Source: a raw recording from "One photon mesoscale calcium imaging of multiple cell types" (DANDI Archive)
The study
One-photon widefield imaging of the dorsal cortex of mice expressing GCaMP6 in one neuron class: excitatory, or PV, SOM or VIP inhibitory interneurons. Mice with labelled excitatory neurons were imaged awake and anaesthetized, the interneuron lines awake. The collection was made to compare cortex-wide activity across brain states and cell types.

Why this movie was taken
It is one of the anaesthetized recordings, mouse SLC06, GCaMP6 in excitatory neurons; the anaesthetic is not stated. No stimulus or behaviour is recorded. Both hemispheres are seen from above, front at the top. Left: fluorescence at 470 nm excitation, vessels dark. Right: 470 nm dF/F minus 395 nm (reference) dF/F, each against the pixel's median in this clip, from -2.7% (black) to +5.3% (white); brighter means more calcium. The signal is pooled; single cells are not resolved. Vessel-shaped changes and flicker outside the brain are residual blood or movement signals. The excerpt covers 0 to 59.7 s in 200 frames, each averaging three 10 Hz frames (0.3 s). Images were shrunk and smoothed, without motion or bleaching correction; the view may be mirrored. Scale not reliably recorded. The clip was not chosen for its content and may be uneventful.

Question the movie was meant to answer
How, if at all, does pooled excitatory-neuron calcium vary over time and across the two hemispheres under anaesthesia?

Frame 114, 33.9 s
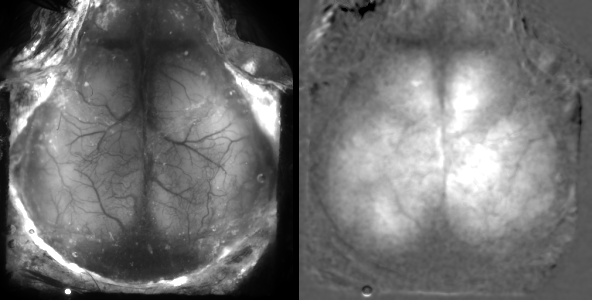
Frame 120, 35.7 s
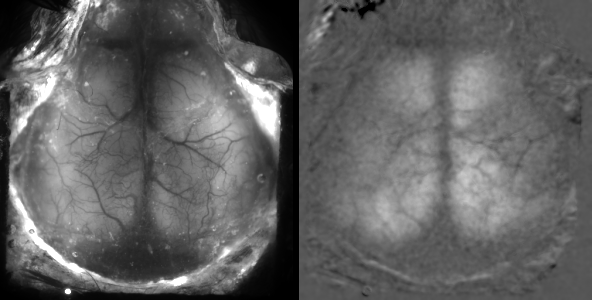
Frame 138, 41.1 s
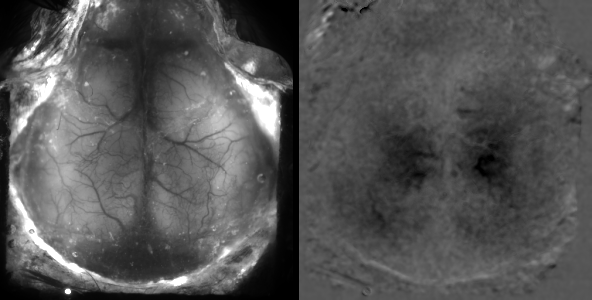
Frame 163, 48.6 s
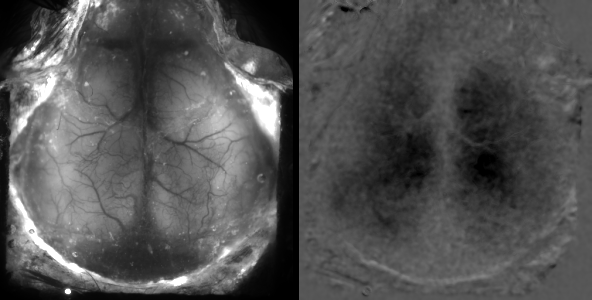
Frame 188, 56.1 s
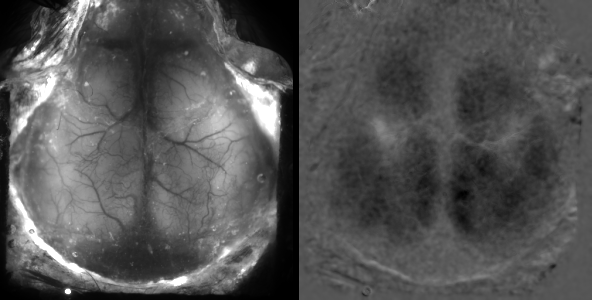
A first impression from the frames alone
The cortex most engaged by the movement episode is then depressed for over ten seconds, beneath ongoing fast switching. Seen: central patches reach about 5% above median at 28.8 s, dip below median from 36.0 s and deepen through 41.1, 44.1 and 47.7 s, while lateral and retrosplenial areas keep activating (44.1 and 42.3 s). Per the notes, uncorrected fluorescence falls further and the reference is low until about 48 s, so subtraction hides part of the fall. Established: raised blood absorption lowers both channels, and the two wavelengths are absorbed differently. Inference: a local, activity-dependent fall in firing (adaptation, lost thalamic drive or inhibition) that does not stop neighbouring networks. Weakness: one episode, and values are relative to a clip median.

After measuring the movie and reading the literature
Most active cortex goes dim after movement burst
After one seven-second movement episode in an anaesthetized mouse, the patches of cortex that had brightened most became slightly dimmer than before for over ten seconds while neighbouring areas kept flickering, and leftover blood signal explains part of this dimming and perhaps most of it.

Firing was not measured, there is no second blood wavelength, and there is one movement episode in this clip; so what follows is about fluorescence.

The mouse moves for about seven seconds (28.5-35.7 s). Excitatory calcium signal rises over the whole dorsal cortex, most in paired central patches (+3.4/+4.5%, against +1.9/+1.4% laterally). Then the centre falls below its pre-movement level, lowest at 47-48 s (-1.4 to -1.8%), beyond any comparable window before movement. Lateral and retrosplenial cortex keep flashing. That part of the observation is confirmed.

Timing and size need correction. The first reader dated the dip from 36 s and thought the subtraction hid some of it. Blood volume in the same patches peaks near 35.5 s and recovers at 50-51 s. Vessels, cerebellum and pre-movement regression show that blood affects 470 nm about 1.2-1.3 times as much as 395 nm, so plain subtraction leaves blood in and exaggerates the early dip. With that factor the centre is still above baseline at 36-41 s, then -0.9, -1.4 and -1.0%. No single factor removes the 48-53 s dip. When the reference is back to baseline, raw fluorescence is 1.1-1.7% low, though matched earlier frames were about 0.7-0.8% low too, so the secure excess is 0.4-0.8%. A slow blood kernel fitted over the pre and post periods absorbs nearly all the dip. That fit is partly circular, but a slow blood error remains a live rival.

Is it less firing? Depth follows the earlier surge (r=-0.61), but it follows the blood map as well. Fast central events shrink no more than frontal ones. A slow offset from calcium extrusion, acidity or metabolism would fit; acid recovery takes about 11 s in fly terminals. I put less firing at 30%.

Elsewhere, a 12 s movement in awake mouse PV02 lifts the PV-cell signal 10.7% centrally and is followed by -4.3%, over a wider area. So 2 of 2 sustained movement episodes were followed by a dip, in different mice, states and cell classes. But a long central surge in awake SLC10 had none, and counting every central surge only 3 of 7 were negative (3 of 5 at k=1.25). A general rule is not supported.

Suppression after strong activation is known (nearest opened: PMC12247559). The likely source article could not be read; nothing accessible reports this event. A new instance of a known kind, mechanism open.

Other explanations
1. Residual blood, single factor. For: same patches, r(hyperaemia, post)=0.88 at 41-48 s with k=1; k about 1.25. Against: reference goes from -2.2 to +1.7 while the signal stays low at k>=1; deficit present at reference crossing. As sole cause about 10%.
2. Slow, oxygenation- or depth-dependent blood error. For: a 0-9 s kernel fitted pre+post absorbs the deficit; blood map predicts depth at least as well as the surge does. Against: kernel trained on the deficit; kernels trained before movement do not absorb it, though they only reach 2.7 s. About 30%.
3. Indicator or calcium handling, pH, flavoprotein or NADH. For: fast events preserved, and at k=1 troughs (p5 -2.1) lie below earlier silence troughs (pre p5 -1.3, minimum -1.8); seen in two cell classes; activity-linked acidification recovers with tau 11 s in fly terminals. Against: at k=1.25 p5 -1.99 is no lower than the pre minimum -1.96; untested in mouse cortex here. About 30%.
4. Reduced firing by adaptation or lost drive. For: depth follows surge, r=-0.61 at k=1.25. Against: partial r only -0.26 to -0.37 with hyperaemia fixed; fast central events fall no more than frontal ones; SLC10 surge had no dip. About 30%.
5. PV-cell inhibition as its source. Against: PV02's PV signal also falls, but other mouse, awake, one event. Below 10%, included in 4.
6. Displacement, bleaching or clip-median baseline: below 5%.

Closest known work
Nearest: PMC12247559 (passages opened): the end of visual stimulation is followed by multiunit activity below baseline (citing Logothetis 2001) and BOLD undershoot linked to inhibition, scaling with stimulus strength. Same: suppression after activation in the activated area. Differs: human and primate vision, no calcium, not movement. Left as new: only the setting (widefield calcium, movement under anaesthesia, >10 s), from one event.
PMC5003860 (passages opened): haemoglobin cross-talk on GCaMP is multiplicative and path-length dependent. Same: the main confound. Differs: no such episode in passages read.
PMC10764905 (passages opened): same 395/470 scheme with regression correction; no undershoot in passages read.
PMC11116703 (passages opened): regional calcium networks across isoflurane depths, red indicator; no post-movement depression in passages read.
PMC4282566 (passages opened): activity-induced acidification, recovery tau 11 s, in fly terminals; supports the indicator rival only.
PMC5759369 (passages opened): blood flow makes false decreases in green autofluorescence that vanish when corrected; different fluorophore.
PMC9687960 (passages opened): scaled subtraction of the reference is standard.

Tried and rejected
- Single-factor blood explanation: k swept 0.3-2; k>=1.6 roughly abolishes the 41-48 s deficit on the left but not the 48-53 s one. Rejected as sole cause.
- Smaller factor: at k 0.3-0.5 the deficit is deeper at 41-48 s but gone by 53-60 s, so its duration depends on k.
- Lagged blood kernels: trained pre only, deficit stays; trained pre+post, lags to 9 s, deficit nearly gone; lags 0-5.4 s intermediate (-0.55, -0.31 against +0.25 before). Counts against me.
- Reference-matched frames: pre frames also low (-0.80). Counts against me.
- Surge-depth scaling as proof of neural cause: blood map does as well; blocks are not independent. Not decisive.
- Loss of fast events as a sign of local silence: not specific to the centre.
- General rule "long surge, then dip": fails in SLC10, and two of three SLC07 surges (k=1) have none.
- PV02: vessel-scale k before movement unreliable (0.82-3.59), reference never returned to its pre value; deficit persists for k 0.7-1.5 only as tested.
- Searches for post-movement calcium depression under anaesthesia: no direct match.

